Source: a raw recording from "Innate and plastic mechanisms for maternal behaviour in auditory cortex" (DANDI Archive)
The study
Virgin female mice can learn to retrieve isolated pups while co-housed with a mother and litter. The authors imaged calcium in excitatory or inhibitory neurons of the auditory cortex of female mice while playing tones, pup calls and altered calls. They ask how much of the cortex's sensitivity to pup calls is innate and how experience and oxytocin shape it.

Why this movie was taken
It is one of many recordings, not chosen for what it shows. Mouse NV47 (C57BL/6), a co-housed virgin tested every 12 hours, was imaged at several stages; this is the stage when she had just begun to retrieve. Pup calls morphed in tempo (changed interval between syllables) were played; sound times are not stored. Single grey panel, two-photon, in vivo: a calcium indicator (type not recorded) in inhibitory neurons, brighter as calcium rises with firing. 230 frames, about 0.26 s apart, 0 to 58.62 s, an excerpt of raw frames 41-274 of 1220. A 5-frame running mean (1.3 s) and 1.1 px smoothing blur fast changes; contrast is fixed. Motion and bleaching are uncorrected; flickering grain is photon noise. Scale not recorded; the picture may be rotated or mirrored.

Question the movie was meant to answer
Do inhibitory neurons at this stage change in brightness while tempo-morphed pup calls are played, and if so, which ones and when?

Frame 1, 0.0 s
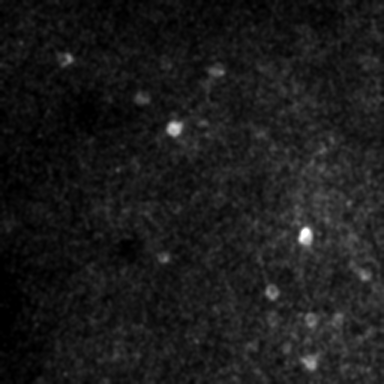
Inhibitory neurons of the auditory cortex are sitting here among excitatory cells that carry no indicator, which is why only a dozen or so somata stand out, widely scattered, as expected for a minority population. In cortex generally, interneurons receive thalamic and local excitatory input and release GABA onto neighbours, setting how strongly and how precisely in time sound drives the circuit. When they fire, calcium enters through voltage-gated channels and the indicator brightens, then fades over a second or more as calcium is cleared. The experiment asks whether changing the interval between pup-call syllables alters this inhibition in a virgin who has just begun retrieving.

At this moment most labelled cells are dim. Several, including the one below the brightest cell and its neighbours, appear as rings, because the indicator fills the cytoplasm and is largely kept out of the nucleus. Two cells are much brighter, and the brightest looks filled throughout. That could mean high ongoing firing, but heavy indicator expression or an unhealthy, calcium-loaded cell would look the same; only change over time can separate these. The faint haze between somata is probably labelled dendrites and axons. With no sound times stored, this single frame cannot be called silent or evoked.

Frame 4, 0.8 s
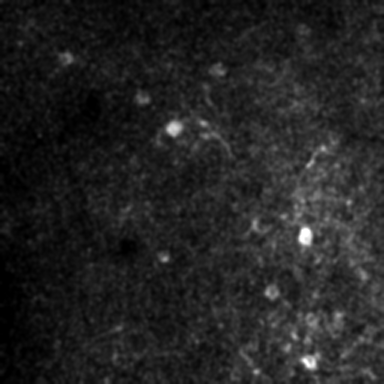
Part of the inhibitory network appears to become active together. Thin neurites of labelled interneurons emerge from the haze at several separate places: a curved process beside the second-brightest soma, a beaded one above the brightest cell, and a small branch point beside that cell. The soma nearest the lower edge also brightens, as does the diffuse neuropil around the brightest cell. The rise builds steadily to 0.8 s, but the running mean would stretch a brief burst into such a ramp. Calcium probably shows early in thin processes because their large surface-to-volume ratio lets a small influx raise its concentration quickly.

Most somata stay dim, so any response is selective or mainly in neurites. A shared input such as a sound, or a movement-related arousal change, could drive it. A slight shift in focal depth could also bring neurites into view, and the soma near the right edge dims meanwhile, so activity is not yet proven. A decay with the cells staying in focus would favour calcium.

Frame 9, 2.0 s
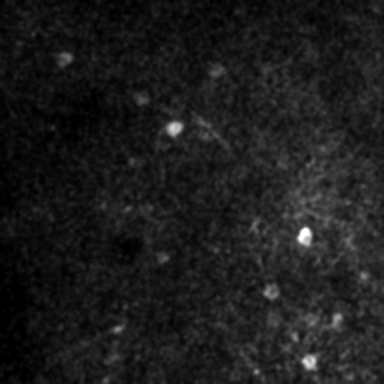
The apparent burst subsides, but a good share of it now looks like the tissue moving through the focal plane rather than interneurons firing. The beaded neurite above the brightest cell and the branch point beside it hold until about 1.3 s, then fade by 2.0 s. Calcium clearance could produce that decay. However, the soma near the right edge, which dimmed as the neurites appeared, is coming back, and another soma above the lowest bright cell sharpens. That lowest cell also changes from an irregular bright patch to a rounder ring. This opposite behaviour, with changes of outline, is what a small brain movement and return would give.

The haze around the brightest cell also falls. Diffuse neuropil should be less sensitive to a small depth change, so some real, shared calcium decay may be mixed in. The two brightest somata stay nearly steady, so they show no clear transient here.

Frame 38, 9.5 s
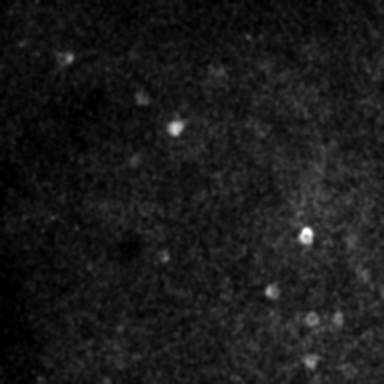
The brightest interneuron probably comes down from a period of raised calcium, but it does not dim alone. It brightens to a peak near 3.3 s, drops by 4.6-5.6 s, is dimmest at about 7.7-8.7 s, at roughly half its peak, and partly recovers by 9.5 s. As it dims, a dark nucleus shows inside a cytoplasmic ring, so its filled look at the start no longer points to a sick cell with indicator in its nucleus; display clipping may have hidden the ring. The second-brightest soma also sinks by about a quarter and recovers, and a dim soma diagonally above it falls and returns almost in step with the brightest cell. The ring-shaped soma below the brightest cell and the soma farthest across the field hold steady, which argues against bleaching or a general loss of signal. A shared drive to some interneurons, or a slight change of depth, could link the cells that dip together, so the calcium reading is likely, not certain.

The neurites seen earlier do not return, and the haze around the brightest cell stays lower. The lowest bright soma loses most of its extra brightness by 3.3 s, while a neighbour above it sharpens into a ring, which fits a settled focal plane. No population-wide response is evident here.

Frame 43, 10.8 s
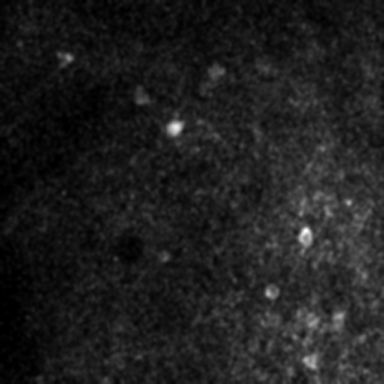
The tissue seems to move through the focal plane again, probably with some real calcium rise in the neuropil. From about 10.0 s, the haze of interneuron dendrites and axons brightens around the brightest cell and the ring-shaped somata below it, and bright spots and short processes are clear by 10.5-10.8 s. Cell outlines change too: the brightest soma becomes a longer, dimmer ring with a process below it, its ring-shaped neighbours lose their clean edges, and a faint new ring appears beside them. Far from there, a dim soma below the second-brightest cell fades while a pair above it emerges. Such opposite changes point to depth movement.

The haze rises on one side only, so local input to neurites could contribute, or the field could be tilting. The brightest cell again shows its nucleus as it dims, now alongside clear movement, so my earlier reading of its dimming as likely calcium decay is weaker. The second-brightest cell stays nearly steady, and no soma gives a convincing transient.

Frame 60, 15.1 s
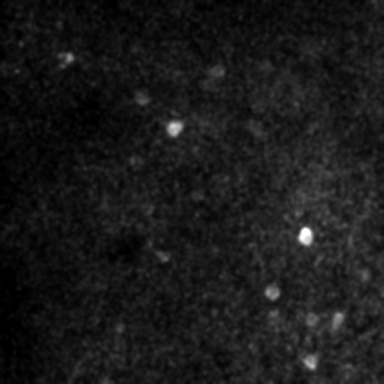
The brightest interneuron probably raises its calcium again, while the shared signal in the surrounding neurites fades. Its soma fills from a ring at 10.8 s to a nearly solid, intense body by 12.8 s and stays there to 15.1 s, longer than one brief burst would explain, so sustained firing is possible. The haze around it peaks near 11.5 s, then falls, so soma and neuropil do not follow one common drive.

A second interneuron gives a cleaner candidate for a brief transient. The outer soma of the ring-shaped group, on the side toward the field's edge, brightens by about half and peaks near 14.3 s, then is dimming by 15.1 s. Its outline is kept and the haze is already falling, so a short burst of its own followed by clearance fits well.

The curved process beside the second-brightest soma returns, clearest at 11.5-12.8 s and gone by 15.1 s, suggesting that the tissue revisited a plane close to that of 0.8 s. The brightest cell looked filled then but was a ring as this episode began, so depth alone explains its changes less well. A depth difference or clipping could still mask its nucleus. No population-wide response is evident.

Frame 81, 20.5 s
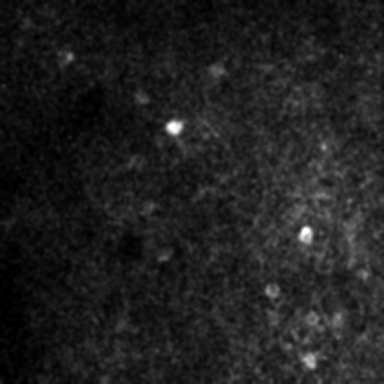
The network of labelled dendrites and axons probably raises its calcium again, just as the brightest interneuron has come down from its high state. That soma stays nearly solid to 16.9 s, then declines slowly until its nucleus shows at 18.7-19.5 s while the haze is still low and other cells keep roughly their outlines, which favours calcium clearance after firing slows. It has not refilled by 20.5 s.

Between 19.5 and 20.5 s, the neuropil brightens across much of the side around this cell. The second-brightest soma, already a little brighter from about 16 s while the haze was low, now brightens further, and a process appears beneath it. This could be its first real response, and its early start does not simply follow the neuropil. Fine processes and sharper rings emerge among the lower somata while cells on the opposite side dim, however, so depth movement probably contributes.

Similar episodes began near 0, 10 and now 20 s. That spacing hints at a repeated trigger, perhaps sound driving neuropil input or a startle-like movement, but three events without sound times cannot establish it.

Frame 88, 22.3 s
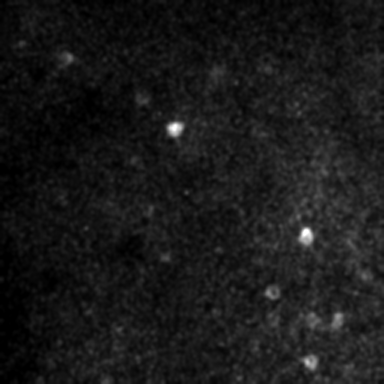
The shared rise in the interneurons' dendrites and axons ends within about two seconds, as it did after the first episode. The neuropil around the brightest cell stays high to 21.0 s, then falls steadily and broadly to 22.3 s, a pace that fits calcium clearance. Yet the plane also shifts: the spot and short processes above that cell vanish by 21.5 s, a different thin oblique process appears briefly, and the lowest bright soma turns from an irregular patch into a ring, just as near 2 s.

The brightest soma fills in again by about 21.5 s and holds while its surroundings darken. Neuropil rise followed by somatic filling also occurred after 10 s, so delayed firing is possible, but a return to the same depth after each movement would repeat the pattern too. The second-brightest soma slips back as the process beneath it disappears, which weakens my suggestion of a first real response there. The other somata show no clear transient.

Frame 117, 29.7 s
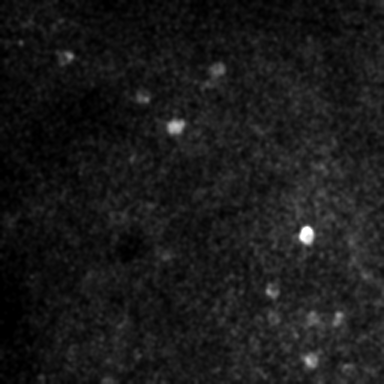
The brightest interneuron probably goes through a full cycle of calcium clearance and renewed firing. Its soma dims over 22.3-24.8 s, stays low and unevenly filled to about 27.1 s, then climbs to a solid body brighter than at 22.3 s by 29.7 s. The haze does not rise with it, and this filling comes without a neuropil surge just before it, which weakens my idea of delayed firing after neuropil input. Two dim somata near the second-brightest cell rise along with it from about 28.5 s, so it may not be acting alone.

Other interneurons change while it is low. The outer soma of the ring-shaped group brightens briefly, peaking near 22.8-23.3 s. The lowest bright soma then rises by about half over 24.5-26.3 s, keeping a clear ring outline, and falls again by 27.5 s. The haze is quiet both times, so separate calcium transients are plausible.

Movement remains a problem. The whole field slips sideways by a small fraction of a cell width at 27.1-28.2 s, just as the lowest soma blurs and the brightest one starts to climb. A plane shift could therefore have helped produce both changes and the emergence of the two dim somata, while the second-brightest cell becomes broader and dimmer. No change can be tied to a call.

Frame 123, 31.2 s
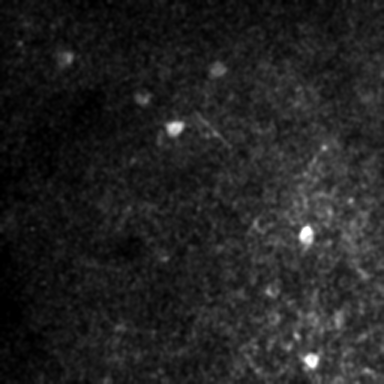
The shared neurite episode returns for a fourth time, about 10 to 11 s after the last, which strengthens the case for a repeated trigger such as a sound or a sound-evoked movement. From about 30.7 s, the haze of interneuron dendrites and axons brightens around the brightest cell and the somata below it. By 31.2 s the lowest bright soma is also clearly brighter, which could be real calcium entry.

The plane is shifting too. A thin oblique process sharpens beside the second-brightest soma from 30.7 s, then the spot and process above the brightest cell return from 31.0 s. In the episode after 20 s, that spot vanished as an oblique process appeared. If it is the same process, the reversed order suggests tissue passing back through the same depths. The ring-shaped somata blur as well.

The brightest interneuron was already filled before this rise and stays so, which further weakens the idea that its firing follows neuropil input.

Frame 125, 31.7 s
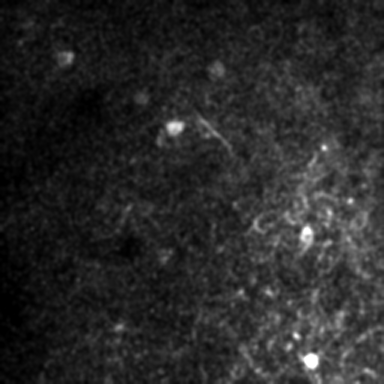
The interneurons' dendrites and axons continue to brighten around the brightest cell, but the tissue is clearly still moving in depth. Between 31.2 and 31.7 s, curled neurites sharpen around that cell, some bordering round dark spaces. These may be inhibitory processes wrapping unlabelled cell bodies, as basket-cell axons do in cortex, though this resolution cannot show contacts. The brightest soma loses its solid fill, revealing a darker interior and a longer process below; a half-second change alongside new outlines fits refocusing better than calcium clearance.

The lowest bright soma instead becomes a solid, more intense body, so real calcium entry remains possible, but a cut through a different part of the cell would look similar. A ring-shaped soma between them shrinks to a spot, and a dim soma near the second-brightest cell fades.

The oblique process strengthens while the spot above the brightest cell persists, so my earlier idea that their order marks successive depths is weaker.

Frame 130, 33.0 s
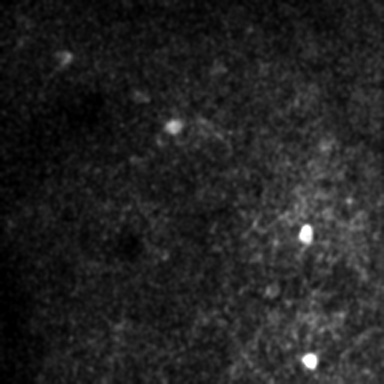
The tissue settles back toward its earlier focal plane, and the lowest bright interneuron is left with what now looks like a real calcium rise. In the first and third episodes this cell turned from an irregular patch into a ring as the movement ended. This time it stays a solid, intense body and keeps brightening slightly to 33.0 s, about a second after the surrounding haze has peaked near 32.0 s, while the beads and neurites beside it fade. A different resting depth could still contribute, but sustained firing or slow clearance after a burst fits better.

The brightest interneuron refills within about a second, from 32.3 to 33.0 s, as the process below it shortens. The ring-shaped soma between the two cells regrows from a spot to a round body, though it stays dim. These reversals support reading the brightest cell's brief dimming as refocusing, with its calcium probably high throughout.

The curled neurites, the spot above and the oblique process all fade, whereas some diffuse haze remains around the brightest cell, so a shared neuropil calcium signal may be outlasting the movement. The somata elsewhere show no rise.

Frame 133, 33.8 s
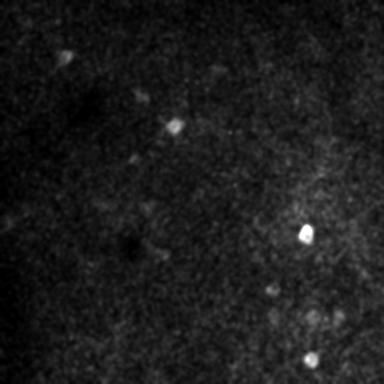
The shared neurite episode ends here, and the lowest bright interneuron comes down with it. That soma, solid and intense at 33.0 s, dims over the next 0.8 s into a rounder body with a paler centre, so my reading of sustained firing was too strong. A brief calcium rise now being cleared remains possible, but the same change of outline ended earlier episodes and fits the cell returning to its usual depth.

The tissue is still refocusing: the ring-shaped somata just above that cell emerge from blurred neuropil by 33.5-33.8 s, while the oblique process beside the second-brightest soma disappears. The haze of dendrites and axons around the brightest cell also falls smoothly and broadly, so calcium clearance probably contributes, with the running mean softening its pace.

The brightest interneuron stays almost fully filled, with only a small dark spot inside, as its surroundings darken. Its high calcium therefore outlasts the shared episode, as expected if its firing is largely independent.

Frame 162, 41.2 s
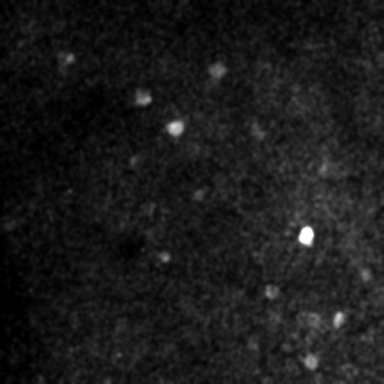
Several interneurons brighten together here, the nearest thing yet to a group response. The brightest one dims from 33.8 to 37.4 s, showing an unevenly filled interior, then becomes solid by 38.7 s and stays so to 41.2 s. The soma diagonally above the second-brightest cell rises about fourfold over the same rise, peaks at 39.9 s as a bright crescent of cytoplasm, and is already falling by 41.2 s. The second-brightest cell gains nearly half by 39.9 s, and the outer one of the ring-shaped group doubles and is still climbing. A shared excitatory input or a change of arousal could recruit them.

The response is selective. The ring-shaped soma below the brightest cell changes little, the lowest bright soma stays near the level it reached by 37 s, and the soma farthest across the field barely dims.

A new resting depth could explain part of it, since faint somata emerge at several sites and a process appears above the second-brightest cell. However, the field hardly moves sideways over 38-41 s, and a depth change alone would not easily make one cell rise and fall within a few seconds while others keep climbing. Calcium therefore seems at least as likely as refocusing.

The haze shows no strong surge by 41.2 s, so a fifth neurite episode has not clearly begun.

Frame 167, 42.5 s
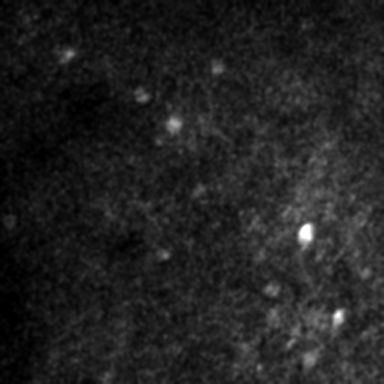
The shared neurite episode returns for a fifth time, about 11 s after the fourth began, which strengthens the case for a repeated trigger. From about 42.0 s, the haze of interneuron dendrites and axons brightens around the brightest cell and among the lower somata, and short processes emerge by 42.5 s.

The brain is moving too: widely separated somata slip together in one direction by a fraction of a cell width. The brightest interneuron loses some of its lower fill as a process appears beneath it, and the second-brightest cell dims by about a third, so refocusing probably explains much of this. Its diagonal neighbour was already declining from 39.9 s, so its further fall could be calcium clearance. Sound-evoked movement could link trigger and shift, but sound times are missing.

The outer soma of the ring-shaped group, which has been climbing since about 38 s, becomes still more intense and peaks near 42.2-42.5 s. Its rise began well before the neurites appeared and before the field slipped, making it the best candidate for real calcium entry. The lowest bright soma blurs and dims, unlike in the fourth episode, so its earlier brightening was not a consistent response.

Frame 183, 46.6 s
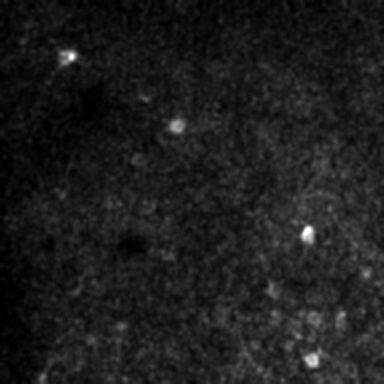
The fifth neurite episode peaks and ends while the tissue makes its largest excursion of the recording so far. Interneuron processes and bright beads stand out around the brightest cell and among the lower somata at 43.3-43.8 s, weaken by 44.5 s and are mostly gone by 45.3 s. The surrounding haze falls too, so shared calcium clearance may contribute. The whole field slips farthest at 43-45 s, by up to about a third of a cell width, and has only partly come back by 46.6 s. The brightest interneuron opens into a dim ring during the episode and refills within about a second after 44.5 s, which fits refocusing.

The outer soma of the ring-shaped group falls steadily from its peak to under half by 44 s. Clearance after its long rise would look like this, but the slip happens at the same time. The somata on either side of the second-brightest cell almost vanish, more abruptly than clearance alone would predict, so the plane has probably left them.

The soma farthest across the field more than doubles from 42.5 to 46.6 s, and its cytoplasm opens into a bright partial ring with a process below it. It keeps brightening while the slip is reversing, so calcium entry is possible, but a better cut through this cell would also do this. The lowest bright soma regains brightness as well.

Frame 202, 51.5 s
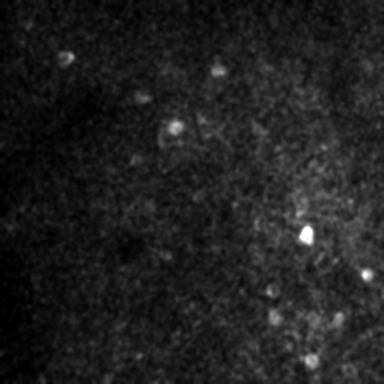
Individual interneurons now give the best candidates so far for separate calcium transients. In the ring-shaped group, the outer soma roughly doubles and peaks near 48.1 s; the soma on the opposite flank, almost invisible until now, rises about fivefold to a peak at 49.1 s, then fades slowly by 51.5 s. The ring between them stays in place with little change. Staggered peaks while the haze is still low fit brief cell-specific firing better than one plane shift.

The tissue drifts back toward its usual position at the same time: the far soma, brightest at about 46.6-46.8 s, thins to a ring by 49 s, while a dim soma above the second-brightest cell, on the side toward the brightest, emerges and persists. The neighbour diagonally opposite it stays faint, so the earlier group rise is not simply repeated.

The soma near the right edge climbs from about 49 s and reaches nearly four times its earlier level by 51.0-51.2 s, becoming a round, filled body. The brightest interneuron, dimmest near 48-49 s, refills. Both begin before most of the neurites appear. By 51.5 s the haze and fine processes stand out again, including the curved process beside the second-brightest soma, so a sixth shared episode is under way, about 8 s after the fifth peaked, probably with movement again.

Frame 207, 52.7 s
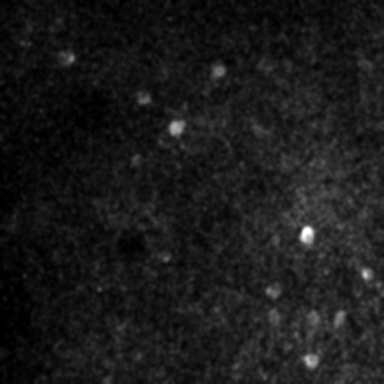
The sixth shared episode is already subsiding. The haze of interneuron dendrites and axons around the brightest cell falls smoothly from 51.7 to 52.7 s, and the short processes beside that cell fade with it. This broad decline over about a second fits calcium clearance after a brief shared input.

The soma near the right edge dims by about a third over the same period. Having climbed before most neurites appeared, it remains a strong candidate for a brief firing episode now being cleared, although its fill becomes lopsided, so a changed cut through the cell may contribute.

Refocusing is evident elsewhere: the middle soma of the lower group emerges from blurred neuropil, the long oblique process near the lowest bright soma disappears, and a different thin, curved process shows beside the second-brightest cell. The brightest interneuron stays intense, with only a slightly darker interior by 52.5 s, so its calcium probably remains high as its surroundings quieten.

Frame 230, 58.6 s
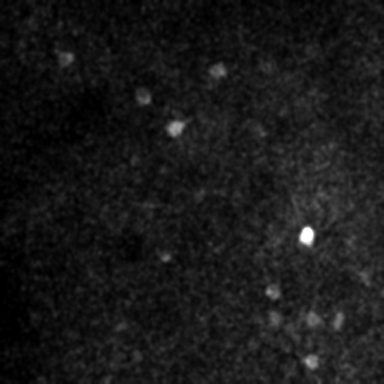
The brightest interneuron probably runs one more cycle of calcium clearance and renewed firing. It dims from 52.7 to 54.8 s, exposing a paler interior, then refills by 56.6 s and stays solid to 58.6 s. Its ring-shaped neighbour below barely changes, which argues against simple refocusing. The soma diagonally above the second-brightest cell nearly vanishes and returns in step with it, as it did during the earlier dimming to 8 s and recovery, so the two may share an input or arousal signal.

The haze also surges at 55.5-57 s, peaking near 56.5 s at about four-fifths the size of the sixth episode, and a bright spot above the brightest cell reappears. This is in effect a seventh shared episode. The brightest soma stays full after the haze falls, so shared input could have helped start its rise. Coming only about 5 s after the sixth peak, this episode shows that such surges can also occur off the roughly 10 s spacing, perhaps through spontaneous movement or arousal.

The soma near the right edge loses most of its brightness by 54.8 s, a pace that fits clearance after brief firing, and fades to an irregular trace by 58.6 s, so depth still contributes. Nothing here ties any of these changes to call tempo.

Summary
Cortical interneurons release GABA onto neighbouring cells, and calcium entering as they fire brightens the indicator. About a dozen scattered somata and a haze of dendrites and axons carry it here. Seven shared neurite episodes peaked near 1.0, 11.5, 21.0, 32.0, 43.5, 51.5 and 56.5 s. Most faded within a few seconds, a pace that fits calcium clearance. Somata changed outline at the same time, and the whole field slipped sideways at 27-28 s and, most strongly, at 42-46 s, so brain movement contributes strongly.

The brightest interneuron dimmed and refilled on a schedule that did not follow these episodes. It was filled at 12.8-16.9 s, low at 24-27 s, filled by 29.7 s, low again near 37, 48 and 54.8 s, and solid from 56.6 to 58.6 s. This probably reflects repeated firing and clearance. It was not wholly alone: a dim soma far across the field, diagonally above the second-brightest cell, rose and fell with it (correlation 0.76), while its ring-shaped neighbour did not. Around 38-42 s several somata brightened together.

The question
The movie answers this partly. Some inhibitory neurons do change in brightness. The clearest brief events, beginning with little haze, were the flank soma that rose about fivefold to 49.1 s, the right-edge soma that rose nearly fourfold to about 51 s, and the outer soma, which peaked at 14.3, 23, 42.2 and 48.1 s. The soma diagonally above the second-brightest cell peaked at 39.9 s. The brightest cell cycled repeatedly. The lowest bright soma rose at 26.3 s with the haze quiet, and at 1.5 and 33.0 s with movement; the far soma's rise to 46.7 s also came with movement. The second-brightest cell rose by about half to 20.9 s and declined over the next 2 s, a possible response partly confounded by an episode. Because sound times are missing, no change can be called a response to a call, and nothing can be said about tempo or the onset of retrieving. Motion, clipping and the running mean also limit timing.

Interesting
First, most shared episodes recur about every 10 s. Two other recordings of this mouse, one with tempo and one with pitch changes, have haze surges every 10.2 s, mostly at the same point of a 40-frame cycle; five of the seven here fall close to that point, one is late during the largest slip, and the last is off the cycle. A recording from another mouse shows no such clear cycle. A regular trigger, probably the trial sound, is therefore likely, but whether it drives neuropil calcium, movement or both is open. Sounds evoke small, stereotyped body movements in head-fixed mice (PMC9905016), and behaviour can shift the focal plane by several micrometres and mimic activity (PMC7318612). Sound times, face video and a calcium-insensitive second label would separate these.

Second, the brightest interneuron stays highly active for seconds and largely ignores the shared episodes, yet shares its slow cycle with a distant soma. The resting neuropil pattern looks no more different between its bright and dim states than within them, which argues against a large depth change but cannot exclude a small one. A common behavioural state or input could link the two cells. I am moderately sure its calcium changes. Pupil and running records, then staining for parvalbumin, somatostatin and VIP, would test this.

Third, curled neurites border round dark spaces at 31.7 s. They might be inhibitory axons around unlabelled excitatory somata, or dendrites passing by chance. My confidence is low. A labelled excitatory population and high-resolution imaging of inhibitory synapses would tell.

